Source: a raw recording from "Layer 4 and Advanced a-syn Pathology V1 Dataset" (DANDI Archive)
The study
Alpha-synuclein preformed fibrils, which seed Lewy-like aggregates, were injected into mouse primary visual cortex (V1), and neuronal calcium was imaged there in living mice months later. The files do not say whether this mouse received fibrils or was a control.

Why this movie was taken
It is one of many runs collected to follow V1 activity, here a spontaneous run 4 months after injection in a live Scnn1a-Cre:GCaMP8s mouse. It was not chosen for what it shows and may be uneventful. Two-photon imaging of GCaMP8s, targeted mainly to layer 4 excitatory neurons; it brightens when they fire and does not label aggregates. Left: fluorescence, fixed contrast. Right: same field, dF/F above each pixel's 30th percentile in this clip, black 0% to white +91%; fine speckle is noise and embossed edges are tissue motion. The clip is an excerpt (raw frames 1485-2084 of 3000, 10 Hz), 4 frames averaged, so 0.4 s per frame, 0 to 59.6 s on the clip's clock; brief events are blurred. Frames were rigidly aligned (largest shift 5 px), smoothed and downsized; bleaching is uncorrected. Spatial scale is not recorded; the view may be rotated or mirrored.

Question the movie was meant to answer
Which cells change in brightness during spontaneous activity, when, how strongly, and are the changes shared between cells or separate?

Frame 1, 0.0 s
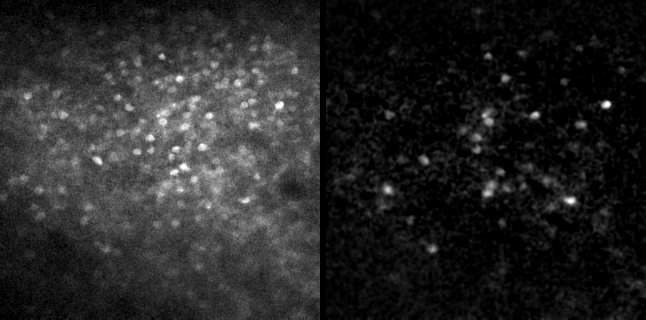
The excitatory neurons filmed here lie mainly in layer 4 of mouse V1, the layer that receives visual input from the thalamus and passes it, through recurrent local connections, to other cortical layers. When one of these cells spikes, voltage-gated channels admit calcium, GCaMP8s binds it and brightens, and the signal fades as calcium is pumped out and the indicator releases it. In a spontaneous run, thalamic drive, recurrent excitation, inhibition and behavioural state together decide which cells fire. Synuclein aggregates could disturb that balance, but this mouse's treatment is unknown and aggregates are unlabelled, so the movie probes activity only.

At the opening, the network is sparsely active: roughly twenty of the many labelled somata stand above their own low-activity level, while most neighbours are near theirs. The strongest are two isolated cells on the same flank of the field, with weaker cells in small groups in the densely labelled centre and a few farther out. Resting brightness does not predict activity, since many bright somata are nearly silent in dF/F; it probably reflects indicator level and focus as well as calcium. One 0.4 s average cannot show whether these cells fired together or are decaying from separate earlier bursts.

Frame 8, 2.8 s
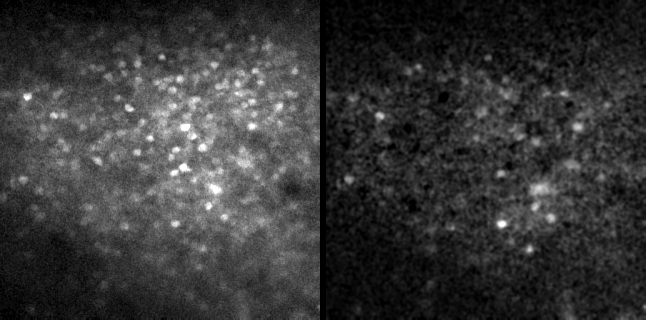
The network hands activity from one set of neurons to another, with a lull between. The two strong flank cells hold their calcium through 0.4 s, then fade in parallel to about half their peak by 1.6 s, as expected when spiking stops and calcium is cleared. Their shared decline hints at a common bout, though their onsets were not captured. A neuron below the dense centre, weak at first and climbing at 0.4 s, is the strongest cell by 0.8 s and stays high through 2.8 s, outlasting its neighbours; repeated spiking probably sustains it.

From 2.0 s a local group ignites nearby: a diffuse patch builds into a bright focus, and adjacent somata join by 2.8 s. Meanwhile the haze between cells rises across much of the field, as it did more weakly at 0.4 s, while some somata stay dark against it. Less active somata keep almost the same contrast above their surroundings as the haze climbs, which favours shared dendritic and axonal (neuropil) activity over a uniform brightness or focus change. Recurrent excitation or common thalamic input could recruit such a group; the movie cannot separate them.

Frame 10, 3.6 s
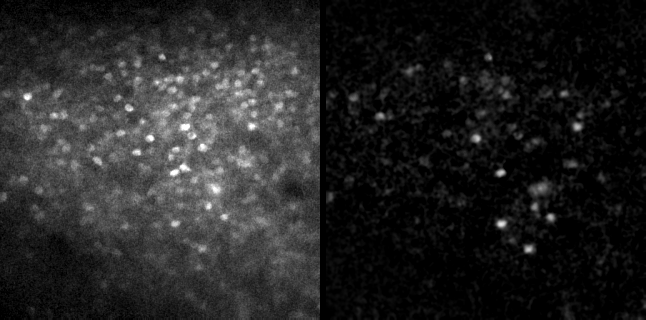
The shared background signal subsides while a sparse set of neurons keeps its calcium. Haze is still present at 3.2 s but nearly gone by 3.6 s across the field, leaving active somata isolated. This fits a brief wave of synaptic, dendritic and axonal activity ending, with somatic calcium outlasting it; in mouse V1, neuropil signals fluctuate coherently over at least 200 µm [PMC5519560]. The tissue stays registered and less active somata lose only about 5% of their contrast as the haze drops, so a focus or brightness change explains little of the fall.

Recruitment is staggered. The diffuse patch declines from 3.2 s, whereas the lowest cell of that group and one on its far side toward the edge strengthen at 3.2 s and then ease. A central neuron that was already moderately active since 0.8 s rises again at 3.2 s and stays high; another just above it also rises at 3.2 s and stands out at 3.6 s. The long-active neuron below the centre loses only a little once the falling haze is allowed for, so its spiking has probably not ended. Shared excitation probably raises many cells' chance of firing, with each cell's own inputs setting when it spikes.

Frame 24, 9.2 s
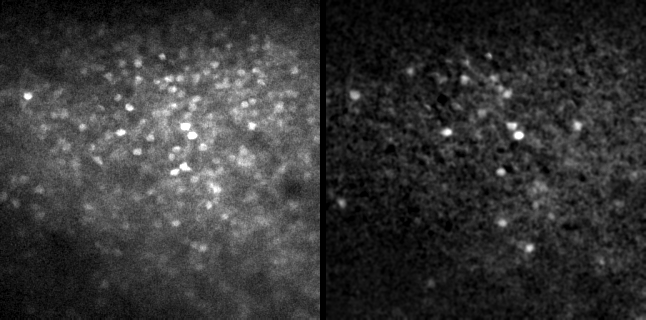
A new pair of adjacent central neurons takes over as the strongest source of activity. At 3.6 s the lower one is a faint ring, as expected for GCaMP8s excluded from the nucleus. It climbs from 4.8 s, both are bright by 5.6 s, and the lower brightens further and stays very bright through 9.2 s, far longer than a single spike's signal, so it is probably firing repeatedly. Its partner weakens at 7.2 s and recovers from 8.4 s, so even touching cells share an onset but not a spike pattern.

Elsewhere, a neuron in the upper group peaks at 6.0 s and declines to about half that by 8.4 s, and one beside the centre is newly bright at 9.2 s. Haze does not wait until then: it pulses near 4.8, 6.0 and 8.4 s and is high again at 9.2 s, with lulls between.

Most active cells sit low at 4.0 to 4.4 s, when the haze is also absent. Less active somata keep their contrast then, so this is more likely a real network lull than a focus shift. The long-active neuron below the centre returns to its earlier peak by 6.8 s, so its long bout continues through that lull.

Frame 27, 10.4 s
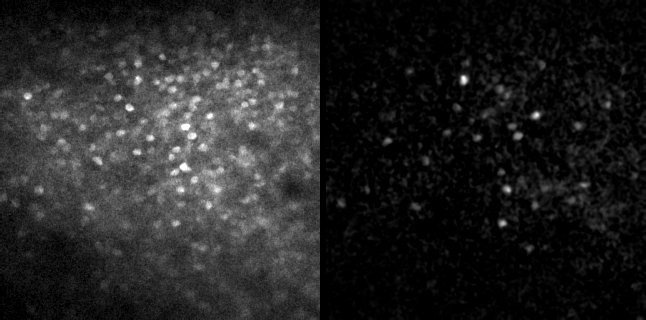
As another broad wave of activity ends, an unusually synchronous set of neurons switches on. Between 9.2 and 9.6 s about fifteen cells jump together, more than chance overlap of independent onsets would give: one just above the central pair, several below the centre near a diffuse patch, and others out on the flanks. Some of them, including the two flank cells, also led at 0.0 s, so part of that opening group has returned. The intercellular haze is still high at 9.6 s, mostly gone by 10.0 s and very low by 10.4 s, repeating the sequence seen around 3 s. The cell above the pair and one in the upper group remain the brightest at 10.4 s, consistent with spiking during the wave and slower somatic calcium clearance.

The central pair winds down, the upper cell falling first and the lower declining stepwise, so its sustained firing has probably slowed or stopped.

Some cells dim just as others appear at 9.6 s, but registration and the contrast of less active somata are unchanged, so a focus shift is not needed to explain the exchange. Common input or recurrent excitation could recruit such a group.

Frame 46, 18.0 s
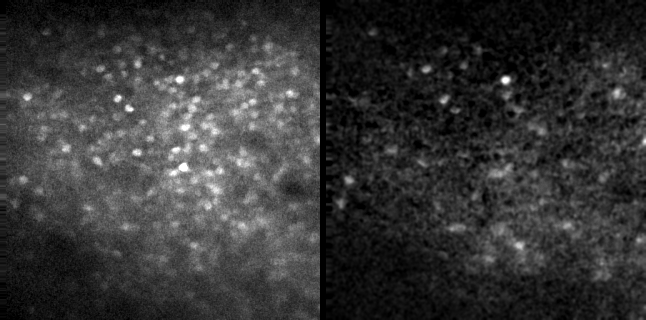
After a quiet moment near 11 s, the network recruits a new set of neurons in one step, and one of them holds its activity far longer than the rest. An upper-central neuron goes from weak at 11.6 s to very bright at 12.0 s and is still bright at 18.0 s, probably through repeated spiking. A neuron below the centre and two on one flank rise in the same 0.4 s step, then decline over seconds. Haze is still very low at that moment, so these somata share an onset without the broad signal. A small lower cluster joins by 12.8 s and peaks near 16.0 s, and a neuron on the opposite edge switches on at 14.0 to 14.4 s. Shared excitation may open the episode, but local inputs probably set each cell's duration.

Haze then pulses at 12.8, 14.0 and 16.0 s and is gone at 13.6 and 16.8 s, while the strongest somata persist. It returns at 17.2 s and stays high to 18.0 s, with several newly bright cells on both flanks. Arousal or movement could drive such shared neuropil activity, but this time the tissue shifts clearly from 17.2 s and somata lose contrast, so a focus shift could mimic part of it.

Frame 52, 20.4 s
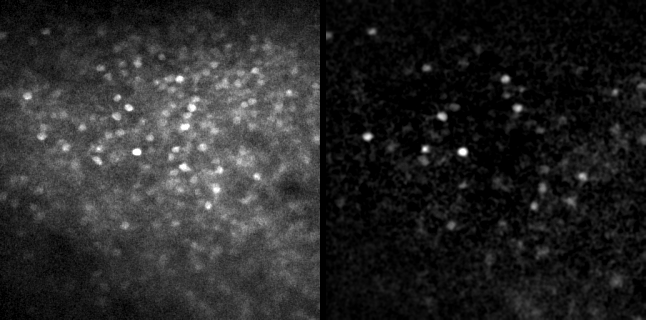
Two widely separated neurons, one on the flank and one left of the dense centre, take over as the strongest sources while the upper-central neuron falls to a lower, partly sustained level. Both newcomers emerge at 18.4 s, are very bright by 18.8 to 19.2 s and stay high until they ease at 20.4 s. They begin rising while the tissue is displaced but stay bright after it settles, so calcium entry from repeated spiking explains them better than motion. Their matched timing suggests shared drive, although it could be coincidence.

Other cells keep their own schedules: one on the opposite flank peaks around 18.4 to 18.8 s and fades, while one below the centre peaks at 19.6 to 20.0 s.

Haze ebbs, then briefly returns at 20.0 s, strongest toward one flank, and has collapsed by 20.4 s as several scattered somata strengthen. That uneven spread favours regional neuropil activity over uniform brightening. Several established cells dim in the same step, but the tissue has resettled by then and less active somata keep their contrast, so falling calcium and lost background are the likelier reasons.

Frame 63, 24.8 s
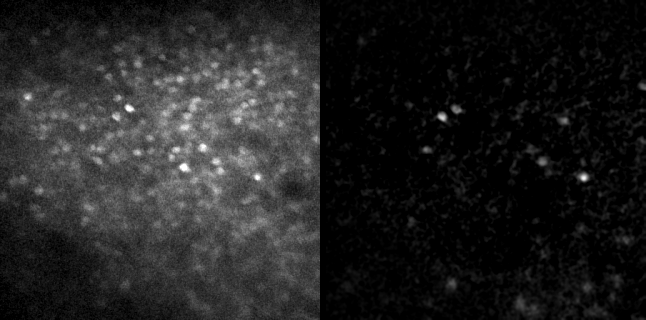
The network thins to a few neurons as activity passes to new cells without the broad haze that accompanied earlier episodes. The two leading cells wind down separately: the flank neuron is faint by 21.2 s, while its counterpart left of the centre declines until about 22.8 s, so their similar onset did not mean a matched end. Most active cells are low at 21.2 to 21.6 s; less active somata lose little contrast, so this is mainly ended spiking and calcium clearance, with focus a minor factor at most.

A neuron near the dark, probably vascular, gap had already brightened by 20.8 s, dips with the others, strengthens again from 22.0 s, peaks around 22.8 to 23.6 s and remains active at 24.8 s. A cell nearer the centre follows later, peaking near 23.6 s and then fading. Between the centre and the flank, one neuron stays active throughout while its neighbour joins from 22.0 s. These staggered courses suggest cell-specific input or local recurrence rather than one shared burst. Weak haze along the lower edge from 22.4 s could be regional neuropil activity. Somata lose some sharpness after 24 s, so the last part of this decline may include a small focus change.

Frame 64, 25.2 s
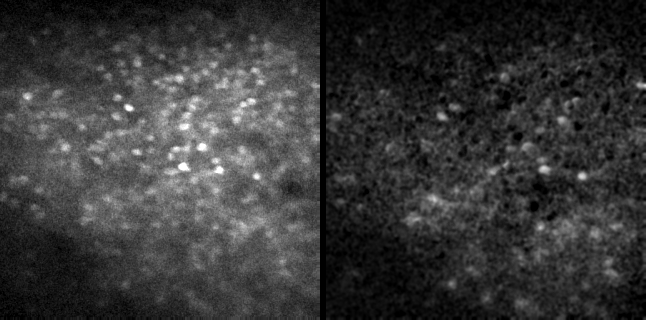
The broad shared signal returns abruptly, rising within one 0.4 s step after several seconds of sparse, largely haze-free activity. It is strongest in the lower half, where weak haze was already present, and many round, soma-sized spots stay dark against it. This probably reflects a wave of synaptic and axonal activity that does not recruit every local cell. However, the pair left of the centre gains less than the background around it while other somata appear, and a few somata lose their contrast for this one frame as the tissue shifts slightly, so displacement contributes. Movement or arousal could cause both.

Between the centre and the flank, the cell just below the one active since about 22.8 s jumps from near its baseline to among the brightest in the field. Its upper neighbour does not fall, but rises only about as much as the haze, and the neuron near the dark gap barely moves or dims. Simple motion therefore cannot explain the jump; new spiking is plausible, though a depth change remains possible. A short, thin streak below the centre could be an active dendrite or a motion edge.

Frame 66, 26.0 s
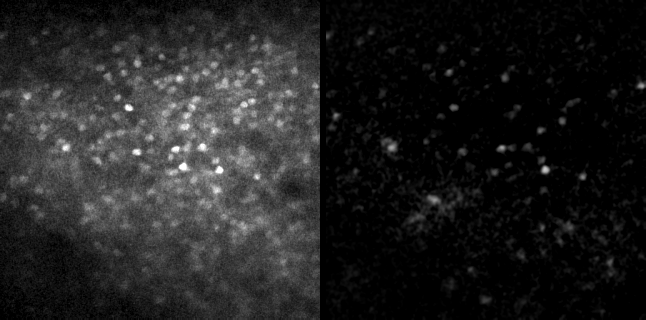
The broad wave ends, leaving scattered neurons and one local patch of neuropil active. Haze remains high at 25.6 s and collapses across most of the field by 26.0 s, as fast as several earlier endings. It persists around a bright focus below and to one side of the centre, so local dendrites or axons there probably outlast the shared event; uniform dimming would not spare this patch.

The recently brightened neuron between the centre and flank holds its peak at 25.6 s and stays clearly active after the tissue settles, supporting real spiking. A central cell and one on the opposite flank also emerge, while the neuron near the dark gap fades and a lower cell peaks only briefly.

At least one soma that was dark at 25.2 s reappears in the fluorescence as displacement resolves, so some dark spots reflected focus loss, not only unrecruited cells. The thin streak vanishes too, favouring a motion edge.

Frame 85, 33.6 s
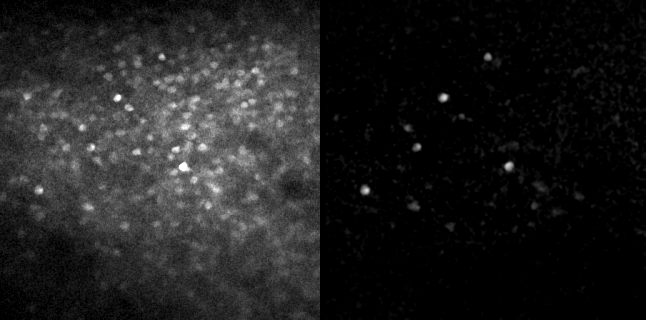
The network passes through a near-silent lull, a longer shared episode, and then a sparse phase led by different neurons. The local patch has faded by 27.2 s, leaving one weak soma there. By 28.4 s the haze is back with several bright cells, including one at the upper edge, one on the flank and one left of the centre. Haze drops out at 28.8 s and returns around 29.6 s while some somata stay dark, consistent with neuropil activity that recruits cells selectively.

Haze is gone from 30.4 to 31.2 s, and the flank cell fades out while the left-of-centre cell declines more slowly. The upper-edge cell dims but keeps about half its earlier signal. Focus and registration are at their best here, so this lull is real quiet rather than a focus loss.

A brief haze pulse at 31.6 s opens the next phase: a cell just below the centre jumps with it, and an upper neuron, already rising at 31.2 s, is very bright by 32.0 s. The upper neuron stays strong at 33.6 s as the cell below the centre holds and another flank cell brightens sharply. With little haze at 33.6 s, these persisting and late increases look like cell-specific spiking.

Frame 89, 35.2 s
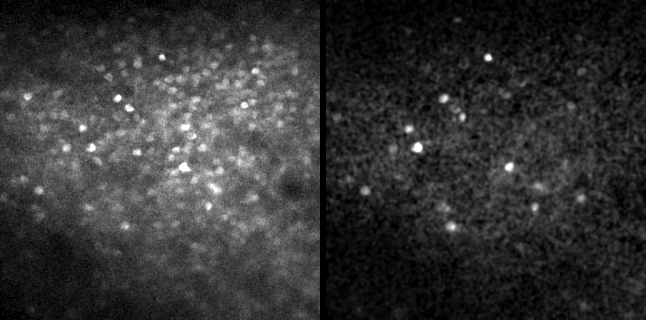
Several neurons fire more strongly as another broad shared episode begins, while the flank cell that brightened at 33.6 s winds down. That cell peaks at 34.0 s and fades through 35.2 s, as expected when spiking stops or slows and calcium is cleared. Haze is almost absent until 34.4 s, then rises across the field within one 0.4 s step. The upper-edge cell and one of two neighbours between centre and flank brighten with it; that neighbour is the strongest cell by 35.2 s, and its partner rises more modestly. A lower cell, already emerging at 34.0 s, strengthens, and several others appear late.

The tissue stays closely registered through this onset and somata stay sharp, so this shared rise does not need movement of the image to explain it. Less active somata gain much less contrast than a uniform brightening would give, and the flank cell goes the opposite way, so the haze is mostly added signal around the cells, probably neuropil activity with some out-of-focus light. Arousal or common input could recruit these neurons; neither was recorded here.

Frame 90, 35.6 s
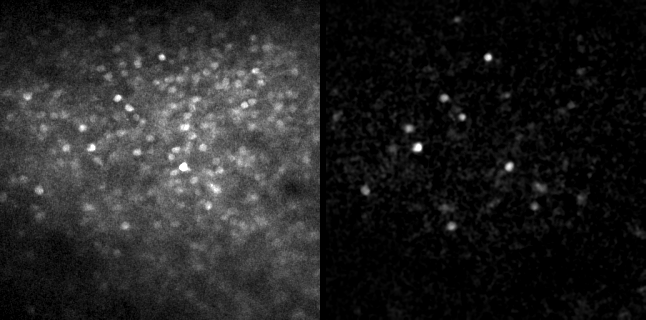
The broad shared signal ends within one 0.4 s step, leaving largely the same neurons active, so the episode closes without recruiting an obvious new set. Haze falls together across the centre and the dim margins. The indicator is quick enough for a brief neuropil wave to end this way, with a half-decay near 0.2 s in fly visual neurons [PMC10060165]. The tissue stays registered and less active somata lose only about 3% of their contrast, so a focus or brightness change is at most a small part of the drop.

The strongest cell between centre and flank stays very bright, and the upper-edge cell and the one just below the centre also hold most of their signal, consistent with continued spiking or slowly clearing calcium. Their weaker companions, including the lower cells, dim more visibly. Because the surrounding haze falls too, part of that dimming is probably lost background rather than ended firing.

A partial ring beside one upper cell disappears as the haze clears. It sits on a soma that was strongly active near 23 s, so a brief, weak signal in its cytoplasm is more likely than a motion edge, though too faint to be sure.

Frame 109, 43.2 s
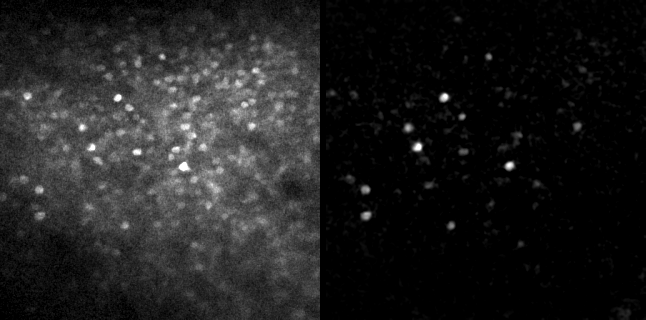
The network keeps a largely fixed core of neurons active for almost eight seconds, instead of quickly passing activity to a new set as before. The strong cell between centre and flank, its upper neighbours and the cell just below the centre remain elevated, with dips, while haze comes and goes in separate pulses near 37.2, 39.2 to 40.0, 41.2 and 42.4 s and is gone by 43.2 s. The fall at 35.6 s was therefore a pause in a longer episode. Repeated spiking, perhaps sustained by arousal or recurrent input, fits this persistence. No lasting change of focus accompanies it, since less active somata hold their contrast throughout.

Around this core, others keep separate schedules. The lower flank cell peaks at 36.8 to 37.2 s and again at 40.8 s, a neuron left of the centre appears at 37.6 to 38.0 s, fades and returns near 39.6 s, and a central neuron peaks near 41.2 s. A second lower-flank neuron comes on at 41.2 s, wanes and is bright again at 42.8 to 43.2 s as the upper-edge cell weakens; such opposite courses favour cell-specific spiking.

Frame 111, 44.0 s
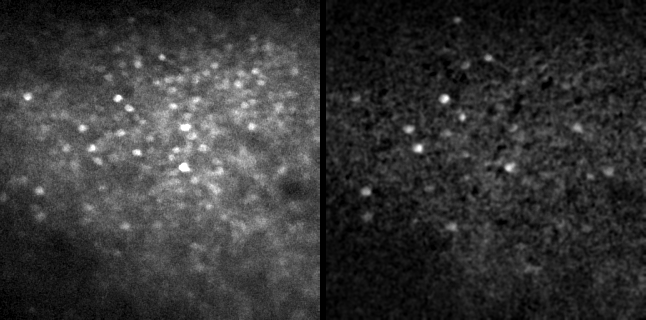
Another broad shared signal begins over the same persistent core of active neurons, while the second lower-flank neuron winds down. That neuron is already dimmer at 43.6 s, before any clear displacement, and falls further at 44.0 s against rising background, as expected if its spiking stopped and calcium is being cleared. Its upper neighbour on the flank holds up better, so the two keep separate schedules.

The strong cell between centre and flank, its upper neighbours and the cell just below the centre stay elevated, probably through continued spiking. Haze is only faint at 43.6 s, then covers most of the field by 44.0 s. A few somata lose contrast in this one frame, which marks a slight, brief tissue shift, but most keep theirs, so focus loss is not general. Movement-linked arousal could drive neuropil activity; the slight shift could only colour part of the haze. A small body at the edge of the dark gap, separate from the neuron active near 23 s, newly stands out at 44.0 s; whether it is spiking or has shifted into focus is not yet clear.

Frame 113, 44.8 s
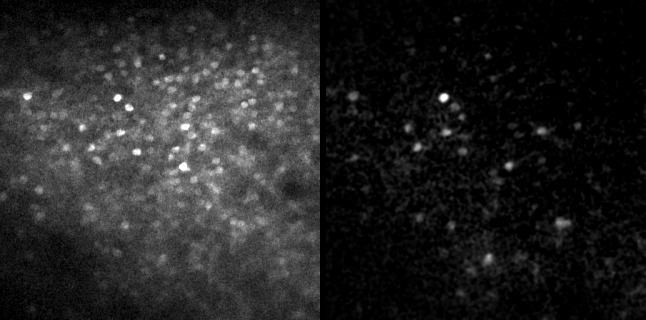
The broad shared signal ends over two steps, most of it in the second, and a partly new set of neurons is left active, so this episode changes the long-lived core rather than just pausing it. Haze is still strong at 44.4 s and nearly gone by 44.8 s. A lower neuron or touching pair beyond the centre appears at 44.4 s and persists more weakly as the haze clears. A neuron left of the centre that fired around 38 to 40 s returns and peaks at 44.4 s. A diffuse patch right of the centre condenses into a compact soma, and a lower-centre cell brightens from a similar patch. Gains against a falling background favour spiking, although the end of the brief tissue shift may have sharpened the two patches.

Within the core, the upper neighbour remains very bright and now leads, while the previously strong cell between centre and flank and its close partner dim. Both lower-flank neurons also fade, probably because spiking stopped.

The small body at the edge of the dark gap is weaker at 44.4 s and gone by 44.8 s, so its appearance was either a brief calcium event or part of the displacement, not sustained activity.

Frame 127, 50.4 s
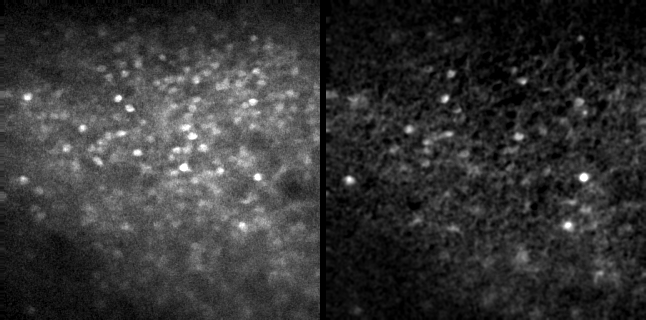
The core's longest-lasting neuron holds its calcium until about 48.8 s, then weakens as another broad shared episode recruits cells on both sides of the field. The lower neurons left by the previous episode mostly fade by 46.8 s, as expected when spiking stops, while a central neuron emerges at 45.6 s, stays active and peaks near 49.2 s. Several core cells and the central neuron jump together at 47.2 s with a brief haze pulse and remain elevated at 47.6 s after it clears, so a shared event probably re-recruits them and their somatic calcium outlasts it.

A lower-flank neuron is rising by 48.4 s, before the haze is strong, and is very bright at 49.2 and 50.4 s with a dip between, favouring real spiking. The neuron near the dark gap that led around 23 s switches on at 49.2 s, is very bright at 49.6 s and still round and bright at 50.4 s. A cell below it fades after 50.0 s as another, apparently one member of the earlier touching pair, lights up. The tissue shifts markedly from 49.6 s and somata lose some contrast, so focus change may dim the core and exaggerate this exchange.

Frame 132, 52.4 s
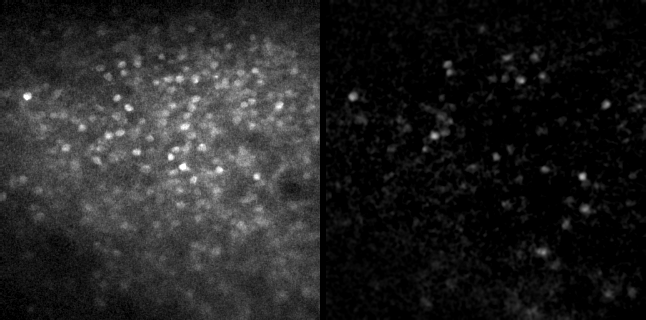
A short-lived burst passes through the network as the broad episode peaks and ends, and a neuron just left of the lower centre shows it most clearly. That cell is inconspicuous at 50.8 s, very bright at 51.2 s and then declines stepwise to a faint soma by 52.4 s. A fast rise and slower fall fit a brief burst of spikes followed by calcium clearance, unlike the sustained bouts seen earlier. Haze around it rises in the same step, suggesting that local neuropil was active too.

An upper group and a neuron on the far flank also emerge from 51.2 to 51.6 s. Returning tissue position may have exaggerated these onsets, but the cells persist as haze recedes. The lower-flank neuron peaks at 50.8 s and drops sharply as the others appear, so focus may contribute to that exchange. The neuron beside the dark gap outlasts the displacement, confirming a sustained calcium event, then weakens at 52.4 s with the haze and most other cells.

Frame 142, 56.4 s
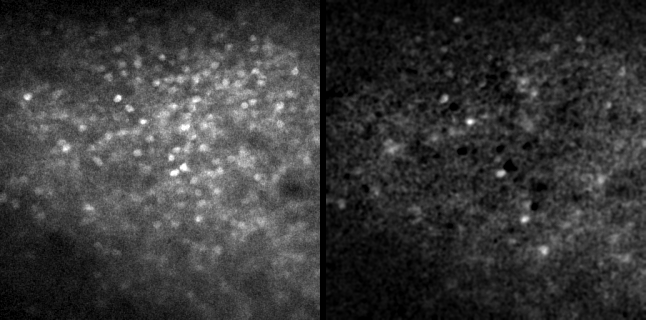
The network passes through a deep lull, a brief shared episode, and then a stronger one led by a different set of neurons. At 52.8 to 53.6 s the earlier cells remain only as faint remnants and the background reaches its lowest level of the clip so far. The tissue is steady and less active somata lose only about 5% of their contrast, so this is mostly a real pause in somatic and neuropil activity, with a small brightness change possible. The neuron beside the dark gap, faint at 53.6 s, revives briefly at 54.4 s and is nearly gone by 55.2 s, ending its long event.

Haze returns at 54.4 s, strongest around a lower patch, and clears by 55.2 s. A lower-centre neuron switches on within this episode, peaks at 54.8 s and stands out against the low background, as do two cells left of the centre, which favours real spiking. The lower-centre cell weakens at 55.6 s and is bright again at 56.4 s, consistent with renewed firing.

By 56.4 s haze covers most of the field, having begun on one flank at 55.6 s, so regional neuropil activity is plausible. Several somata become sharply dark: some lose contrast in a slight tissue shift, while others are visible cells that fail to rise with the haze. A central neuron doubles its brightness above its surroundings at 56.0 s and holds it at 56.4 s as a distinct soma, so its onset is probably real spiking.

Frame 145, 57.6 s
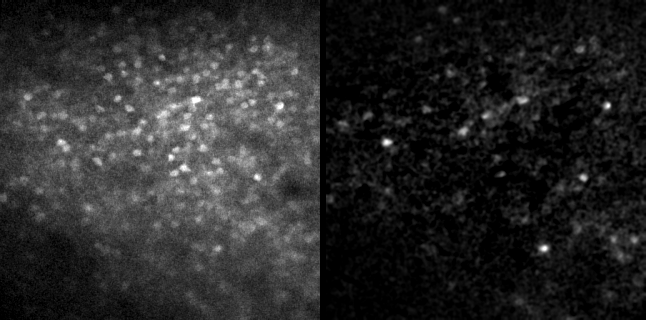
The network hands activity to widely separated neurons as the broad shared signal ends. The lower neuron, already elevated at 56.4 s, brightens to a peak around 57.2 s and holds. A cell on the opposite flank condenses from a diffuse patch into a bright soma, and one on the near flank and the neuron beside the dark gap climb over the same second. These stepwise gains against falling haze favour repeated spiking, probably triggered by shared drive but timed by each cell's own inputs. A short chain of upper-central cells also emerges by 57.2 s, though tissue shift may contribute there.

The earlier leaders wind down: the two cells left of the centre have faded to low levels by 57.2 s and the lower-centre cell declines over the same second, consistent with spiking ending and calcium clearing. The central neuron also dims stepwise over about a second while remaining a distinct soma in the fluorescence, as calcium clearance after a short bout would give; its thin outline in dF/F is what remains beside a steadily bright neighbour that reads as dark. Haze fades over about 1.2 s, more gradually than in most earlier endings, as a decline in neuropil activity could, although the tissue is still shifting.

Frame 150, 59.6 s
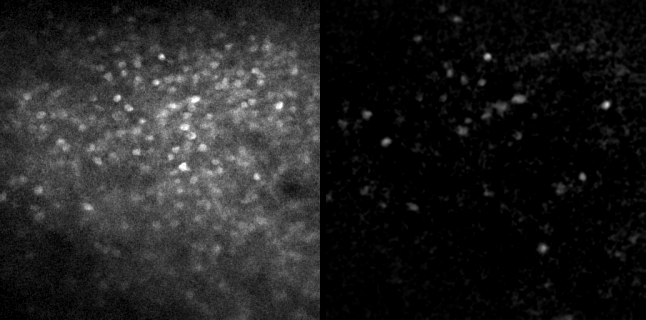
The clip ends with the last group of active neurons winding down at different rates while one new cell switches on. The lower neuron declines stepwise after 58.0 s, as expected when spiking slows and calcium is cleared. The neuron beside the dark gap peaks near 58.4 to 58.8 s before easing, and the flank neuron on that side stays very bright through 59.2 s, probably by continued spiking. The upper-edge cell, active in earlier episodes, emerges at 58.8 s, strengthens at 59.2 s and still stands out at 59.6 s against falling background, which favours real spiking.

Weak haze flickers, then disappears at 59.6 s as nearly every active cell dims. The tissue is steady and less active somata keep nearly all their contrast, so falling activity and lost background explain that drop better than focus loss. The central neuron has returned to its resting level by 58.4 s, ending its bout.

Across the minute, shared episodes recur, but cells keep individual onsets and durations. This suggests common drive shaped by local input; the treatment's effect cannot be judged.

